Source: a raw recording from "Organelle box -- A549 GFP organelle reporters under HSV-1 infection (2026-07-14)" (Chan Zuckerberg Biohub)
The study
Live A549 human lung adenocarcinoma cells, each well carrying one GFP-tagged organelle marker, are left uninfected or given mCherry-tagged herpes simplex virus 1 (HSV-1) at MOI 3 and imaged on a spinning-disk confocal.

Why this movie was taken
It is one of 32 infected fields (wells C2, D2) for this marker, with 18 uninfected fields (A2, B2) for comparison; it was not chosen for what it shows. This is well D2. Top left: GFP marker, maximum projection that may not span the whole cell depth. The archive names it EDC4 (P-bodies), but this is doubtful: the pattern matches ATG101 (autophagosome formation sites) on other plates, so lines may have been swapped. Top right: label-free phase, one plane. Bottom left: viral mCherry, reporting infected cells, one plane. Bottom right: Hoechst (DNA), one plane. Six frames at 0, 3, 6, 9, 12 and 15 h after virus addition; 0.351 µm per pixel. Fluorescence is shown at fixed contrast, gamma 0.7; the brightest parts can saturate. There is no correction for bleaching, drift or focus. Cells can move, divide or detach unseen between frames.

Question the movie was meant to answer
Do the GFP marker's pattern and level, cell shape, nuclear DNA staining and viral mCherry change over 15 h after HSV-1 is added, and if so when and in which cells?

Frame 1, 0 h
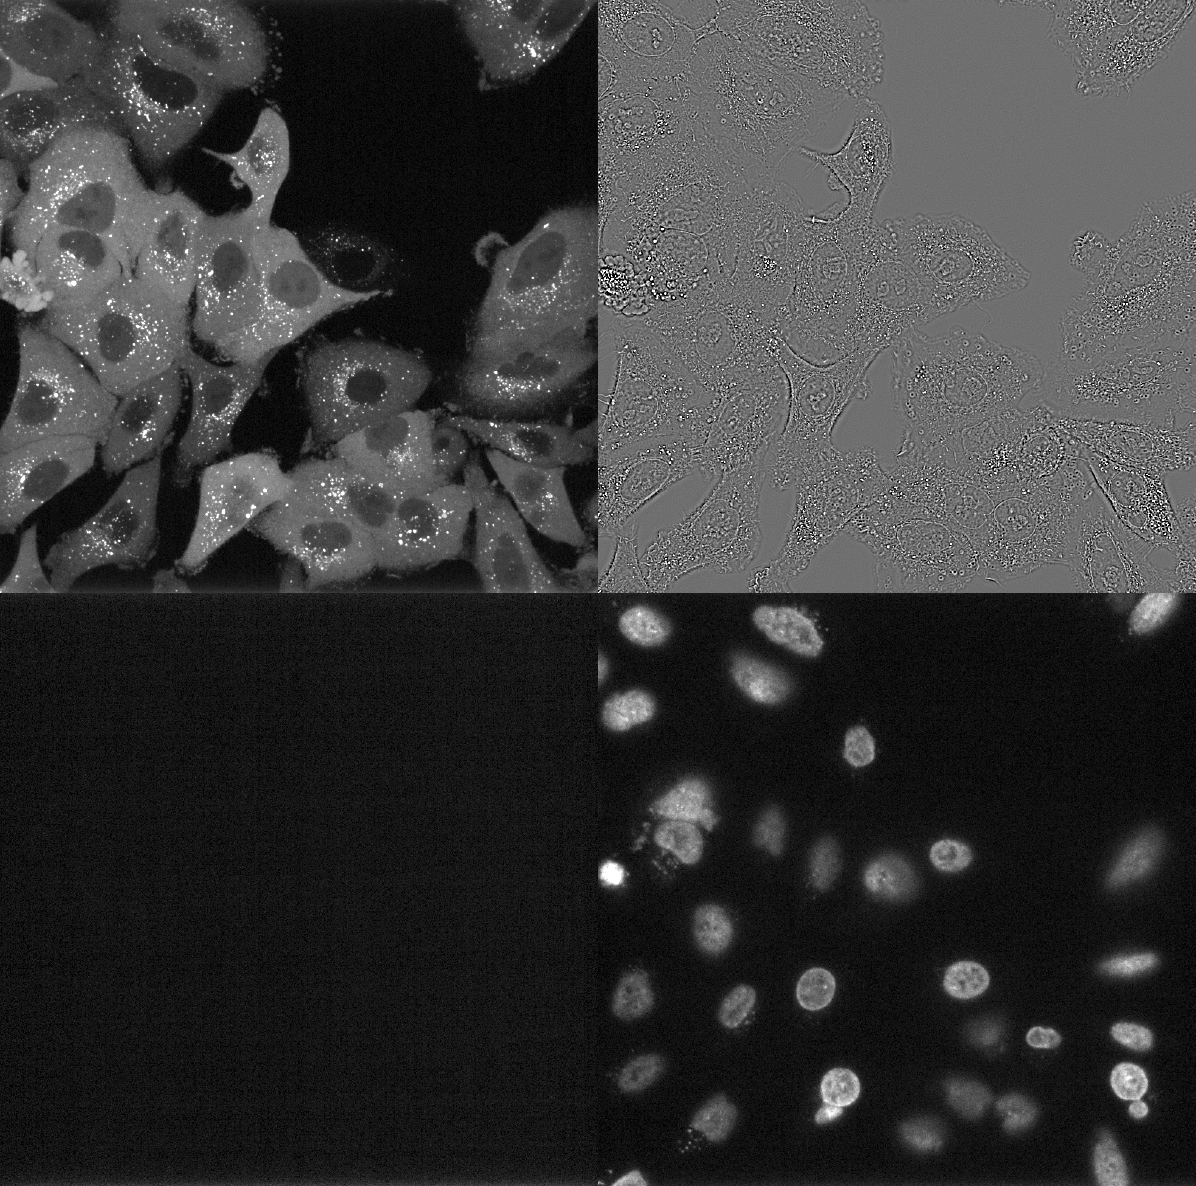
These A549 lung epithelial cells are at the start of infection, before any has made detectable viral product: the mCherry channel holds only background. HSV-1 normally fuses with the cell, sends its capsid along microtubules to a nuclear pore and releases its DNA into the nucleus. Known effects there include replication compartments that displace host chromatin, while viral proteins degrade mRNA and restrain autophagy. The movie asks whether the GFP-tagged compartment, cell shape and DNA staining change as mCherry appears, and in which cells.

Most cells are flat, spread and attached in islands, with oval nuclei of textured chromatin. The GFP protein is mainly cytosolic and largely kept out of nuclei, with dozens of puncta per cell, often massed beside the nucleus. Such numerous, juxtanuclear puncta would fit autophagosome formation sites (ATG101, in the ULK1 initiation complex) at least as well as P-bodies (EDC4, mRNA decapping), but shape alone cannot settle identity. Expression differs among cells; one spread cell at an island's edge has very little cytosolic GFP yet still has puncta.

One blebbed cell with intensely condensed DNA at the left edge is probably dying already, too early to blame on viral replication. Small Hoechst-positive bodies beside several nuclei are likewise part of the baseline.

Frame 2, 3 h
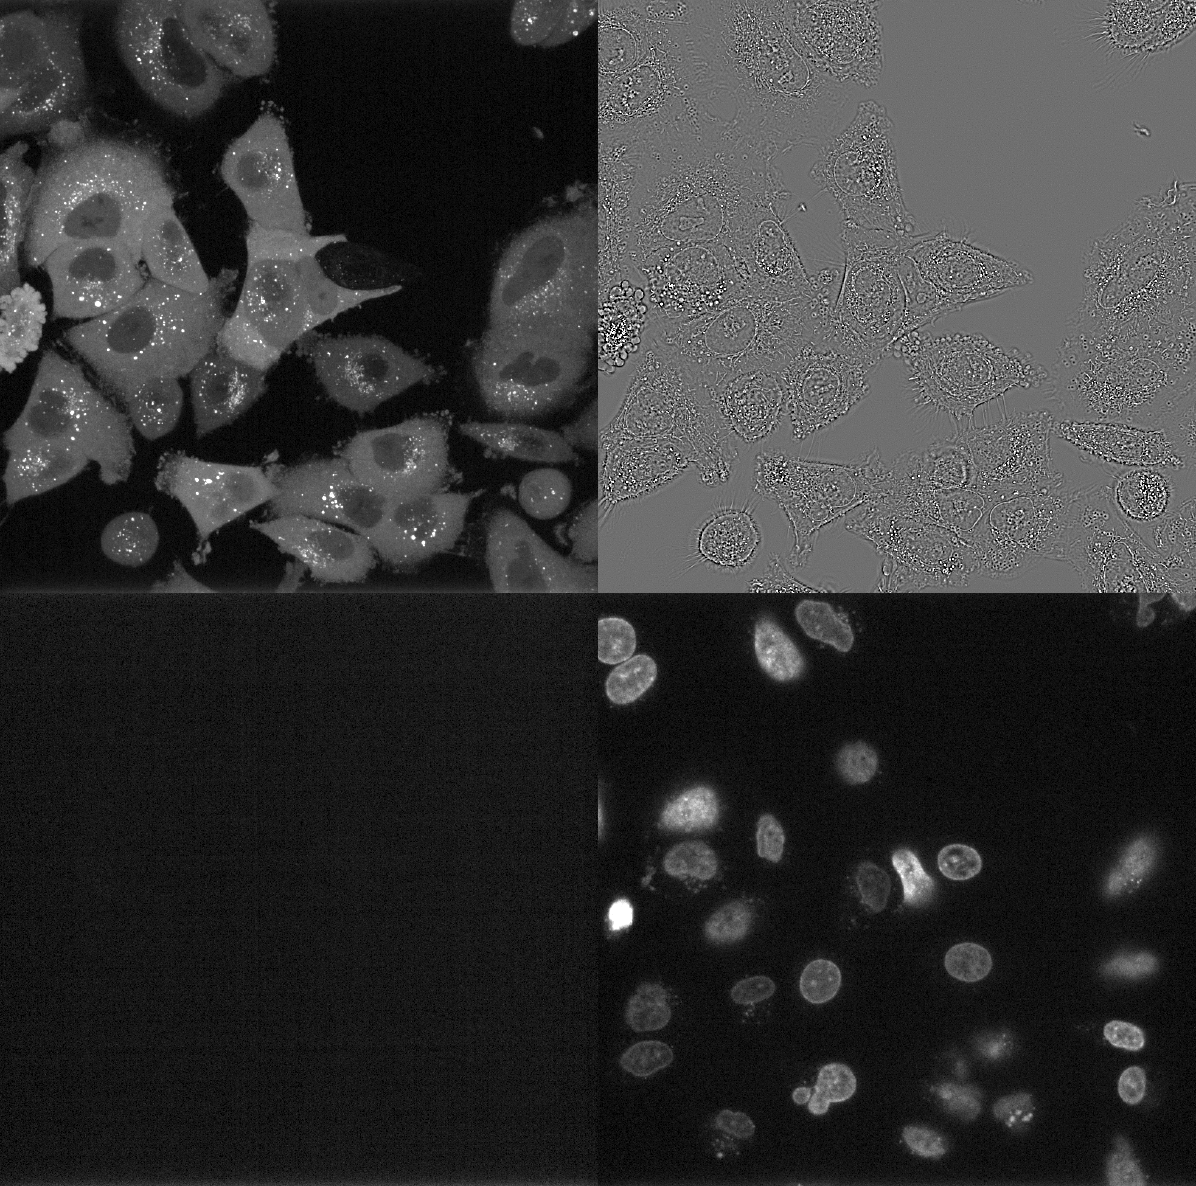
The cells are pulling in and loosening their attachments while the virus reporter remains undetectable. This does not mean infection has failed: HSV-1 can enter and express immediate-early genes within 3 h, and a tagged late protein would appear later. Gaps have opened between neighbours, and many margins have retracted, leaving fine fibres, so cell cover falls from about 67% to 56% of the field. Two cells near the bottom have rounded up. Their Hoechst shows interphase-like nuclei, one small and irregular, not mitotic chromosomes, so loss of adhesion is likelier than division. In three uninfected fields the cells instead spread and covered more ground over the same 3 h, so ordinary culture or imaging is a poor explanation. Early viral effects on actin and adhesion fit better, but the other infected well retracted much less by this time, so a well-specific effect such as the inoculum itself remains possible.

The GFP marker still forms juxtanuclear puncta in most cells, though several have fewer, and a few in the lower island have larger ones. Fewer puncta per cell also appear in two of the three uninfected fields, so this is not a sign of infection. The low-expressing edge cell has lost most of its puncta. The blebs of the dying cell have enlarged. In the centre, an oval cell sits within the arms of a GFP-brighter neighbour whose nucleus is narrow and bright, probably squeezed. I see no consistent chromatin displacement.

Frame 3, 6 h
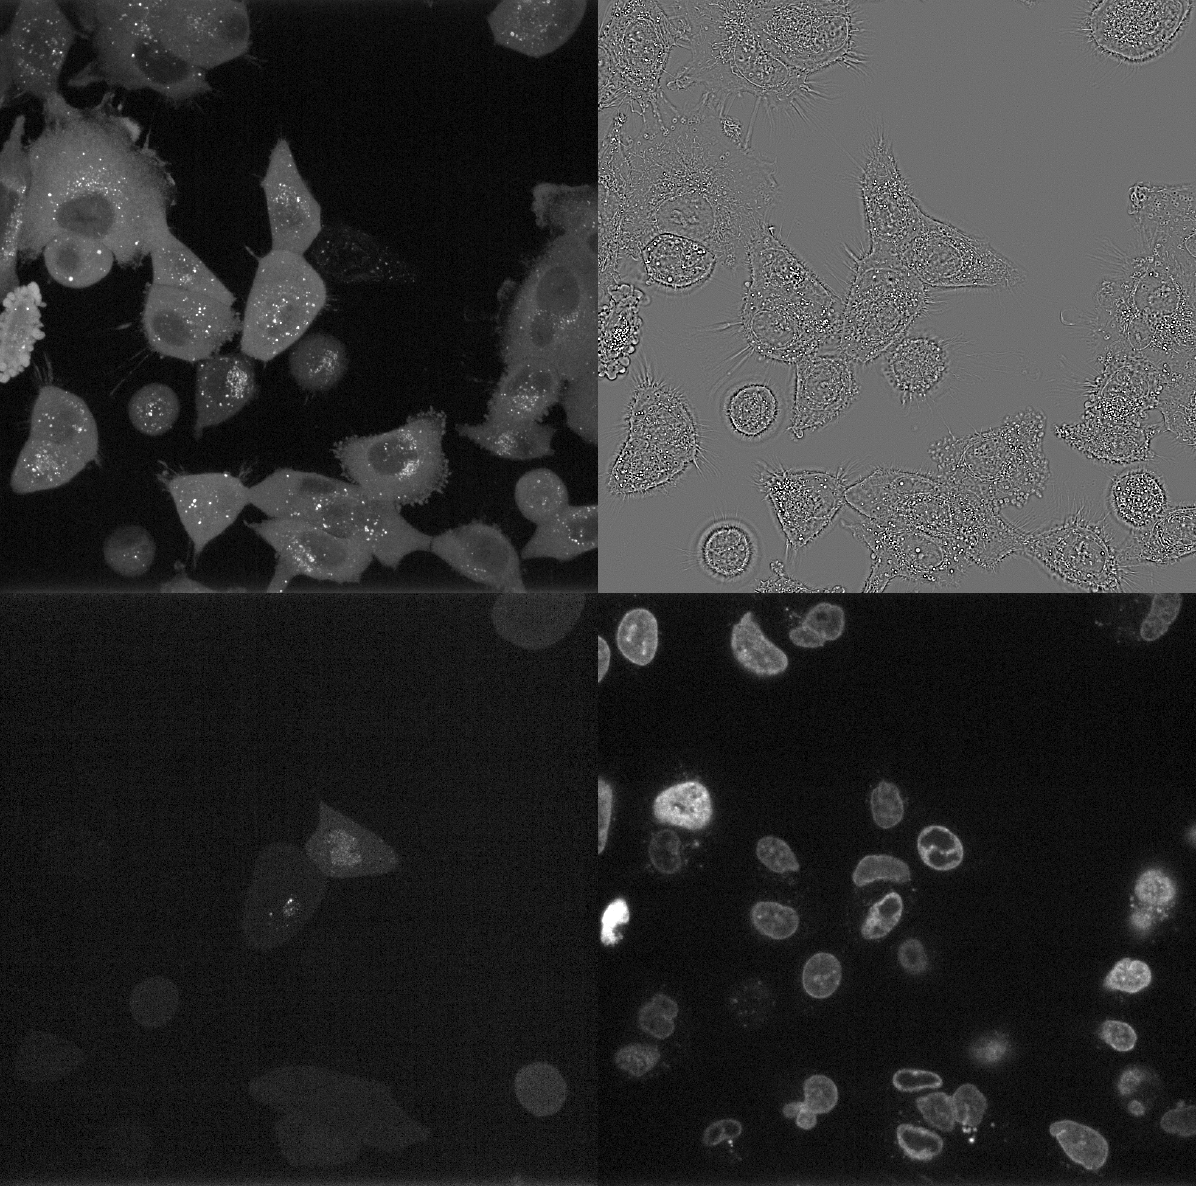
The virus has reached detectable gene expression in a minority of cells, roughly a quarter to a third of nuclei, and some nuclei are being reorganised as expected for HSV-1 replication compartments. In the low-GFP edge cell, mCherry fills the cytoplasm and is strongest over a nucleus whose Hoechst-stained chromatin is now a rim with a bridge. Its neighbour has weaker cytoplasmic mCherry and a bright patch inside a chromatin-poor hole in one of two nuclei. The tagged viral protein probably gathers where viral DNA replicates or capsids assemble. Several lower-island cells, with faint diffuse mCherry, also have hollowed nuclei, so chromatin displacement may precede strong reporter signal.

That neighbour may be a fusion product. At 3 h two cells of different GFP level overlapped here; now both nuclei lie in one outline with even GFP and even mCherry, although only one nucleus has opened. Overlap in projection cannot be excluded.

Retraction continues, with cell cover down to about 44%. Three more cells have rounded, but only one is clearly mCherry-positive; the two already round at 3 h are both positive now, one of them faintly. Rounding therefore tracks the reporter only loosely.

GFP puncta persist in infected cells. The edge cell again shows dim puncta, so its apparent loss at 3 h was not lasting.

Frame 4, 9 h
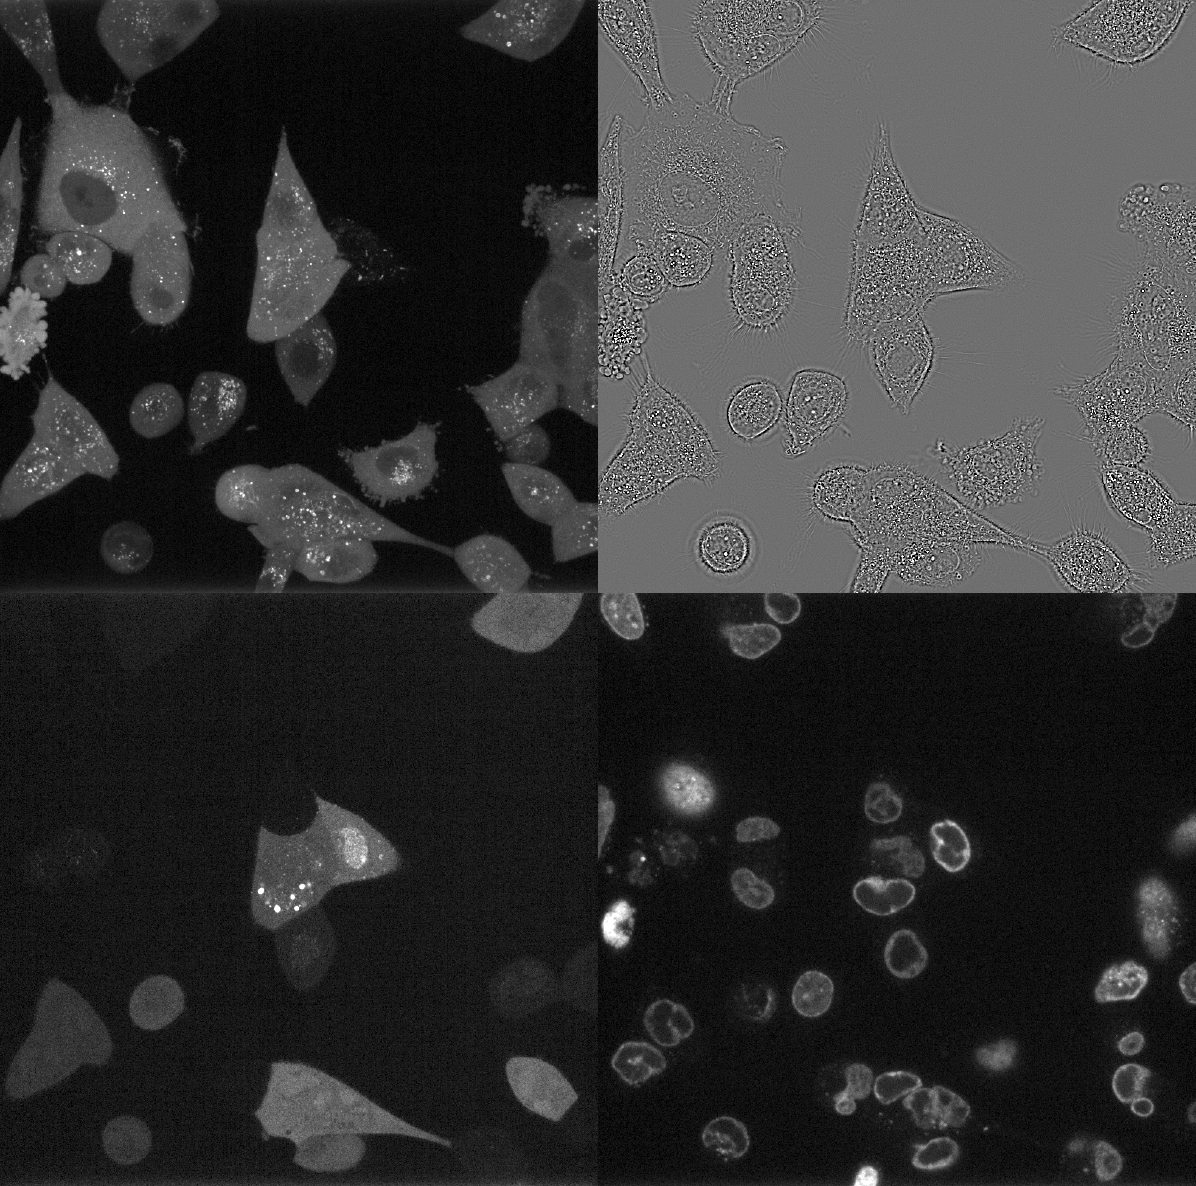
The virus has moved into widespread gene expression, now detectable in over half of the nuclei, with nuclear remodelling advancing alongside it. mCherry has brightened in cells already positive and appeared in several others. The low-GFP edge cell's mCherry fills a nucleus whose chromatin is now mostly a rim. Its two-nucleus neighbour has intense globules inside the lower, similarly hollowed nucleus, where viral protein may be concentrating in replication or assembly sites, or aggregating. Hollowing extends to the left-hand cell group and, less cleanly, to the two cells still round below and beside it, all now mCherry-positive, whereas the small mCherry-negative cell with clustered puncta keeps textured chromatin. A cell in the right-hand group is weakly mCherry-positive with coarse but unopened chromatin, so the two changes are not tightly coupled in every cell.

Rounding is neither irreversible nor specific to reporter-positive cells: two cells rounded at 6 h appear to have re-elongated with hollowed nuclei and mCherry, while a lower-island cell without clear mCherry has rounded. The round cell next to the blebbed one has lost its intact nucleus; its DNA is in granules and it now carries faint mCherry with dots, as does a second round body beside it. The neighbour's sharp mCherry boundary with the cell above argues against fusion there.

GFP puncta remain abundant in strongly positive cells, so infection has not dissolved this compartment; persistence cannot show whether its autophagy or RNA-decay function continues.

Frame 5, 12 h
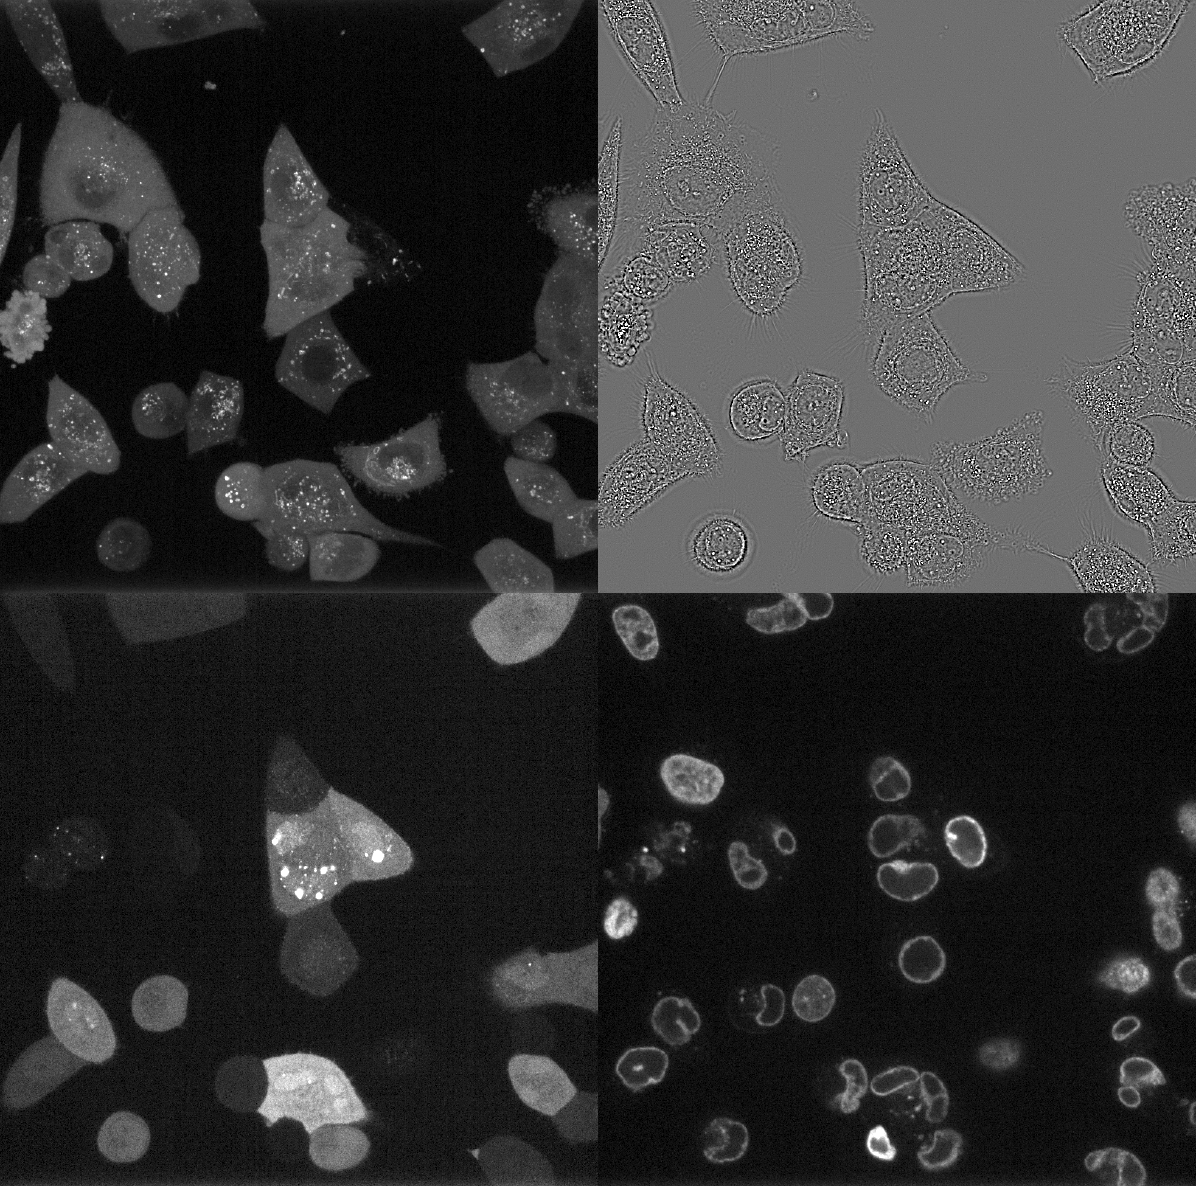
The infection is advanced in the first cells while it is only starting in others, so timing differs cell by cell. In the centre, mCherry in the neighbour is concentrated in large globules inside the hollowed lower nucleus and in a patch with bright spots inside the upper one, whose chromatin has now opened too. The edge cell has one compact body within its own chromatin rim and brighter cytoplasm. Viral product is therefore accumulating inside these nuclei, at assembly sites or as aggregates; in other work a fluorescent tag on the HSV-1 capsid protein VP26 formed nuclear aggregates that often held no capsids (PMC3432071), though the tag here is not stated. GFP still differs sharply between these two cells, which argues against fusion between them.

The main lower-island cell has brightened strongly, with mCherry-rich nuclear areas. The apex cell, whose nucleus was already opening, has become mCherry-positive, and upper-left cells have brightened. The cell below the centre has a complete chromatin rim despite weak mCherry, supporting hollowing as an early step. That order is not universal: a right-hand cell is strongly positive over a nucleus that still looks dense and textured. The left-hand pair, even in mCherry before, is now plainly two cells of unequal brightness. The spread cell beside the lower island shows its first faint mCherry, partly as dots. The large upper-left cell, the small clustered-puncta cell and some right-edge cells keep textured chromatin and no clear mCherry.

Several infected cells remain spread, and GFP puncta persist, encircling the nucleus in the cell below the centre.

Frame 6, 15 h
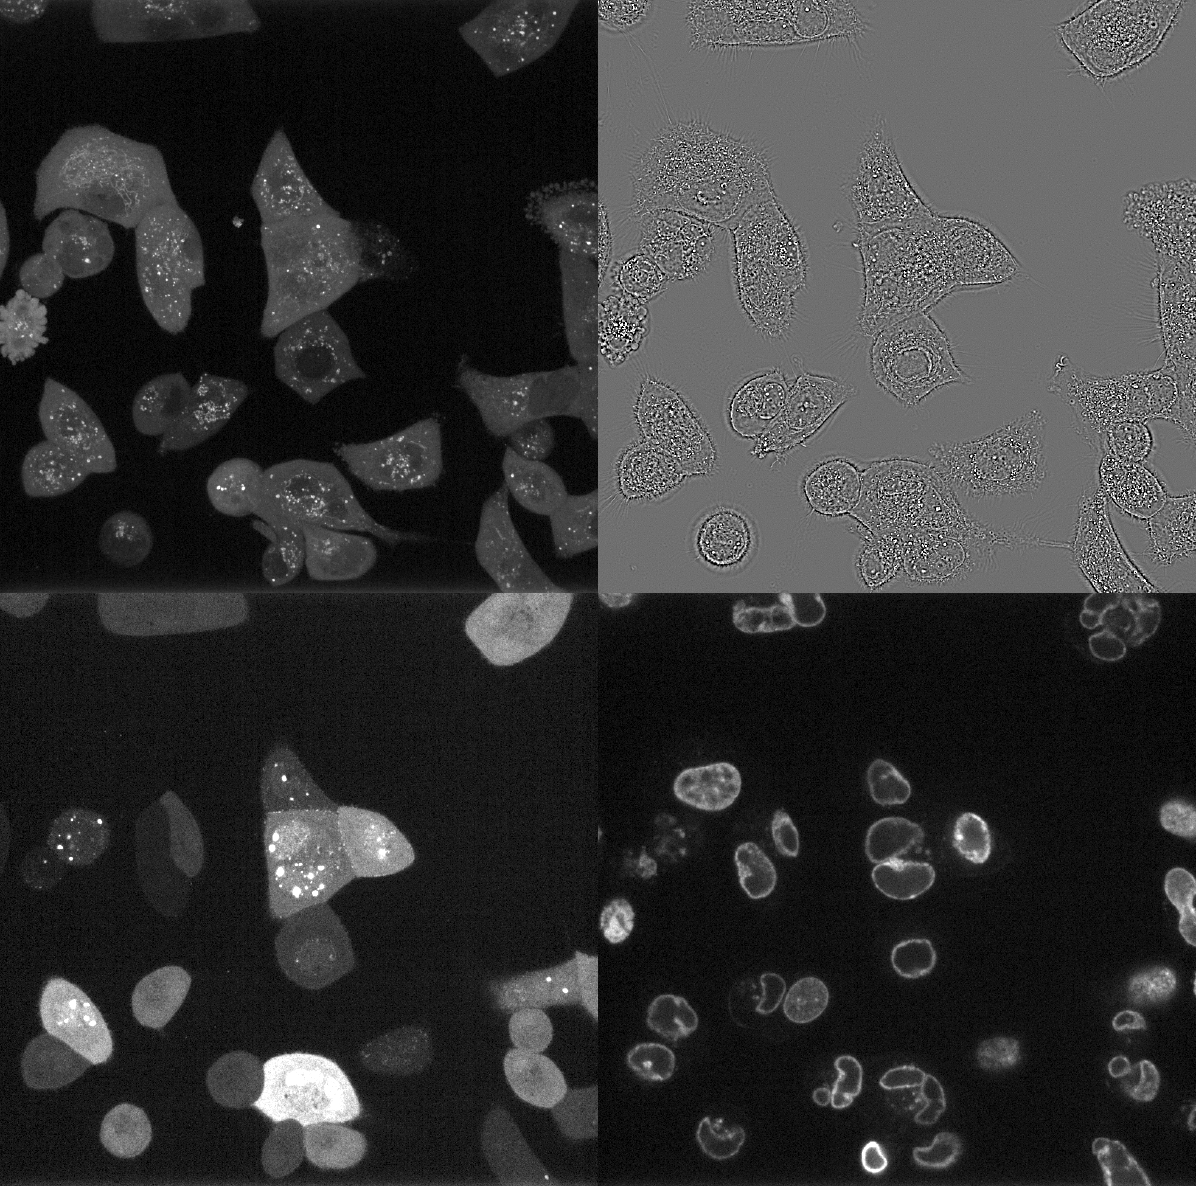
The infection keeps building viral product, and later cells catch up: mCherry now marks about four-fifths of the nuclei. The main lower-island cell is saturating, while the central neighbour and edge cell have nearly levelled off. In the centre, almost all bright mCherry dots lie inside the hollowed nuclei, including several smaller ones within the rim of the cell below, so viral protein is still concentrated in the nucleus. Nothing resolved here shows packaging, egress or spread between cells. The edge cell's single nuclear body has given way to several smaller spots, so it may have broken up, though one optical plane could also have moved off it.

The apex cell, hollowed before it turned positive, has gained bright mCherry puncta inside its nucleus, which again places chromatin displacement first in that cell. The spread cell right of the lower island has strengthened from faint to clear mCherry with many small dots.

The large upper-left cell still has textured chromatin and no clear mCherry, yet its GFP marker has changed most: it now outlines a meshwork of fine threads with puncta beside and over the nucleus, and the cell has contracted. The marker may have been drawn onto a tubular membrane or filament system, but nothing here identifies it, and it happened without detectable viral product. Puncta also persist in positive cells, most of which remain attached: 15 h of infection has neither abolished this compartment nor caused widespread lysis.

